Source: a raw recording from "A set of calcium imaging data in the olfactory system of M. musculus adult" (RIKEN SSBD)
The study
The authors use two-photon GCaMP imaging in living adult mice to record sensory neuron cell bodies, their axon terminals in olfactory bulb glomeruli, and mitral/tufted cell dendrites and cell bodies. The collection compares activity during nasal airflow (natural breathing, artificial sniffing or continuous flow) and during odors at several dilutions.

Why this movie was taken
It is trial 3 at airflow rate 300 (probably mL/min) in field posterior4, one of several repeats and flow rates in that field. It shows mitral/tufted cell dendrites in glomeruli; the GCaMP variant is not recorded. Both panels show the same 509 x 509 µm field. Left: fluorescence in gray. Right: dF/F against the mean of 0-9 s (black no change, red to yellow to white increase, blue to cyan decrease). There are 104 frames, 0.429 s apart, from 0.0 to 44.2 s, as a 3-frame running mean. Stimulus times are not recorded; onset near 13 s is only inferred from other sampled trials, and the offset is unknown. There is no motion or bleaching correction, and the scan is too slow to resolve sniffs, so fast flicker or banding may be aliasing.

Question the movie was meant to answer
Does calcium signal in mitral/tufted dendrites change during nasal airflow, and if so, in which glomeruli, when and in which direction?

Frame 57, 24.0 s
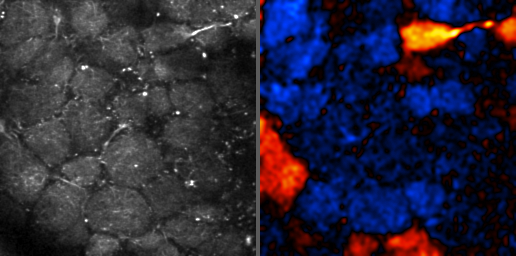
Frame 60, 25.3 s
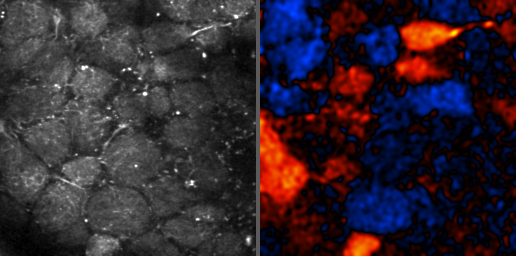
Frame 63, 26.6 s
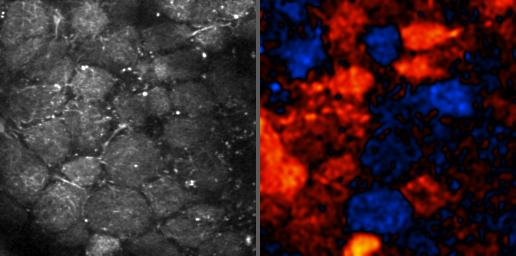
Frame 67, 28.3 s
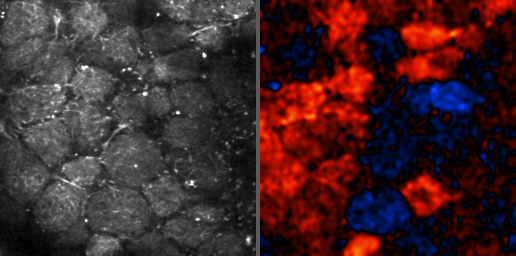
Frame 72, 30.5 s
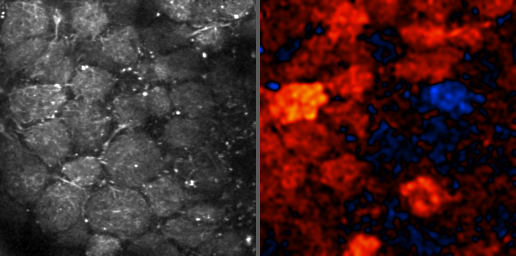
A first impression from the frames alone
A distinct set of tufts responds mainly when flow ends. Frames: between 23.2 and 24.0 s, as the bottom-edge signal collapses, the glomerulus beneath the oval jumps from about 10% below to 19% above its mean, stays strong through about 26-28 s and then fades. Tufts below the tapered glomerulus rise alongside. The notes report the same timing at lower flows, where the bottom-edge response had ended seconds earlier. Inference: this is better explained as a true offset response, or as sensory neurons sensitive to falling pressure, than as release from inhibition by the bottom-edge tufts. Offset responses in the glomerular network are known from other work (PMC3578271), but one tied to airflow ending would suggest the bulb encodes pressure changes in both directions.

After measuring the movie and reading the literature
Some smell-bulb glomeruli light up when airflow stops
In one imaged field of one mouse's olfactory bulb, two spots that barely react when nasal airflow starts begin to brighten about when flow is thought to end, in 6 of 6 opened movies, but they belong to a broader rebound and neither the trigger nor the flow itself was recorded.

What cannot be tested comes first. There is no flow or breathing trace, every trial appears to have the same duration, and no axon-terminal or inhibition-blocked movie was available. Offset locking is inferred and the cause is untested. All movies show one field of one animal.

What is seen is solid. As the strongly driven bottom-edge tuft collapses at about 23.8 s, the small glomerulus beneath the oval (G1) climbs from -13% to +84% by 26.2 s and decays over about ten seconds; tufts below the tapered glomerulus (T2) reach +51%. Both rise in 6 of 6 movies, at rates 50 to 300, and in an unopened seventh folder. Every step exceeds the largest pre-flow step in its own movie, and mean onset change is at most +5%. Outlines stay fixed and drift is under a pixel. A three-frame average blurs timing by about 0.4 s but cannot make a rise lasting seconds.

The useful test is at low flow. In 2 of 2 movies, at 100 and 50, the bottom-edge tuft is below 10% of its peak by 16.8 s, yet G1 waits until 24.2 s. Release from that tuft is not needed, which supports the first reader on that point. Release from another source remains: the oval stays active until offset at low flow.

Several measurements cut against a dedicated OFF class. Between 27 and 34% of tissue pixels rise after offset, and suppressed pixels do so more often. T2 lies below baseline before its rise in 6 of 6 movies. G1 does in 4 of 6, and in the other two it still declined during flow. Left-side glomeruli lag G1 at 300 but start with it at 50-100. G1's peak does not increase with flow (+88% at 50, +53% at 100, +60% at 200), unlike a simple pressure-change signal. Rebound from suppression, resumed breathing and residual odor therefore stay open beside active drive.

So I keep the observation, accept that bottom-edge release is unlikely, and do not accept that the bulb encodes pressure in both directions.

Nearest opened work is PMC3578271, where mouse juxtaglomerular cells and glomerular regions show duration-verified OFF responses to odor; PMC6397952 shows decrement-selective mitral/tufted cells. What is left is airflow instead of odor, in tufts. The probable source paper and Wu 2017 could not be read and may already contain it. Varying flow duration with axon imaging would decide.

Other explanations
1. Release from inhibition by BE: disfavoured, 5-10%, by 2 of 2 low-flow movies. Only one BE spot was measured. Release from other sources is open: the oval stays active until offset at 50-100, and interneurons are unseen.
2. Rebound from flow-evoked suppression, central or sensory: about 40% as main cause. For: all spots decline during flow; T2 suppressed in 6 of 6; left-side glomeruli recover later at 300 (24.8-25.2 s), where suppression is deeper, than at 50-100 (24.0-24.4 s). Against: G1 rises most nearly equally with deep or no net suppression (-0.15 and +0.01 before rises of 0.99 and 0.86).
3. Resumed breathing, or residual, ambient or body odor reaching the epithelium as flow stops: not testable here, 20-25%. It would also be locked to offset.
4. Delayed response to onset: about 10%. Duration seems the same in every movie, so timing alone cannot exclude it; coincidence with collapse of the ON glomeruli makes it unlikely.
5. Artefact: very unlikely. Drift at most 0.5 px, saturation 0.1% of pixels, fixed outlines and opposite signs in neighbours. The 3-frame running mean smears edges by about 0.4 s, so latency differences below that are unresolved, but it cannot create a rise lasting seconds. Single-plane imaging, not a projection; the 0-9 s baseline sets the sign of 'suppressed' but not the step; the unsubtracted offset would shrink dF/F. Slow scanning may hide or alias breathing.
Rivals overlap, so figures need not sum to 1.

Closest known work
NEAREST OPENED: PMC3578271 (passages opened). Mouse juxtaglomerular cells (3%) and glomerular regions (2%) have OFF responses to odor, with varied durations proving offset locking. Same: calcium rise at stimulus end, glomerular layer. Differs: odor and juxtaglomerular cells; here airflow and mitral/tufted tufts, duration not varied. Left as new among papers I could read: airflow rather than odor, in tufts, repeated over 50-300 flow.
PMC6397952 (passages opened): a subset of mouse mitral/tufted cells responds to odor concentration increments or decrements. Differs: odor, sniff-scale.
PMC8691435 (passages opened): clean airflow excites some bee glomeruli and inhibits others. Differs: insect; no offset claim in the passages read.
PMC3027679 (passages opened): rat nasal airflow on and off; continuous flow gives no slow rhythm. Differs: electrophysiology; no offset map in the passages read.
PMC12506969 (passages opened): mice discriminate airflow by nose. No neural offset passage seen.
PMC13116878 (passages opened): airflow shapes basal glomerular activity.
PMC11908152 (opened): no OFF passage found.
PMC6596515 (Wu 2017, airflow patterns in the bulb): tried, not in the open collection. Iwata 2017: not available. Either could already report this.

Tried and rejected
Drift, saturation and display-scaling check: rejected as cause. Pre-flow null steps: smaller for G1 and T2 in every movie. BE-release test at 50 and 100: BE not necessary, 2 of 2.
Against my reading: whole-map correlation of the offset step with 300_3 is 0.94-0.98 for 200-300 but 0.47-0.52 for 50-100; excluding flow-excited pixels gives 0.95, 0.89, 0.73-0.75, so the map is only partly shared across flow. Rebound correlation, T2 suppression in 6 of 6, loss of the fast/slow split at low flow, and non-monotonic G1 amplitude are reported above.
Withdrawn from my first version: that 50_2 shows rebound is insufficient (G1 still declined during flow), and that G1 and T2 are a consistent fast class.
Not used: G1 '3 SD first frame' of 23.2 s (running-mean smear) and the BE 'fall half' of 15-21 s in a check (adaptation, not offset).

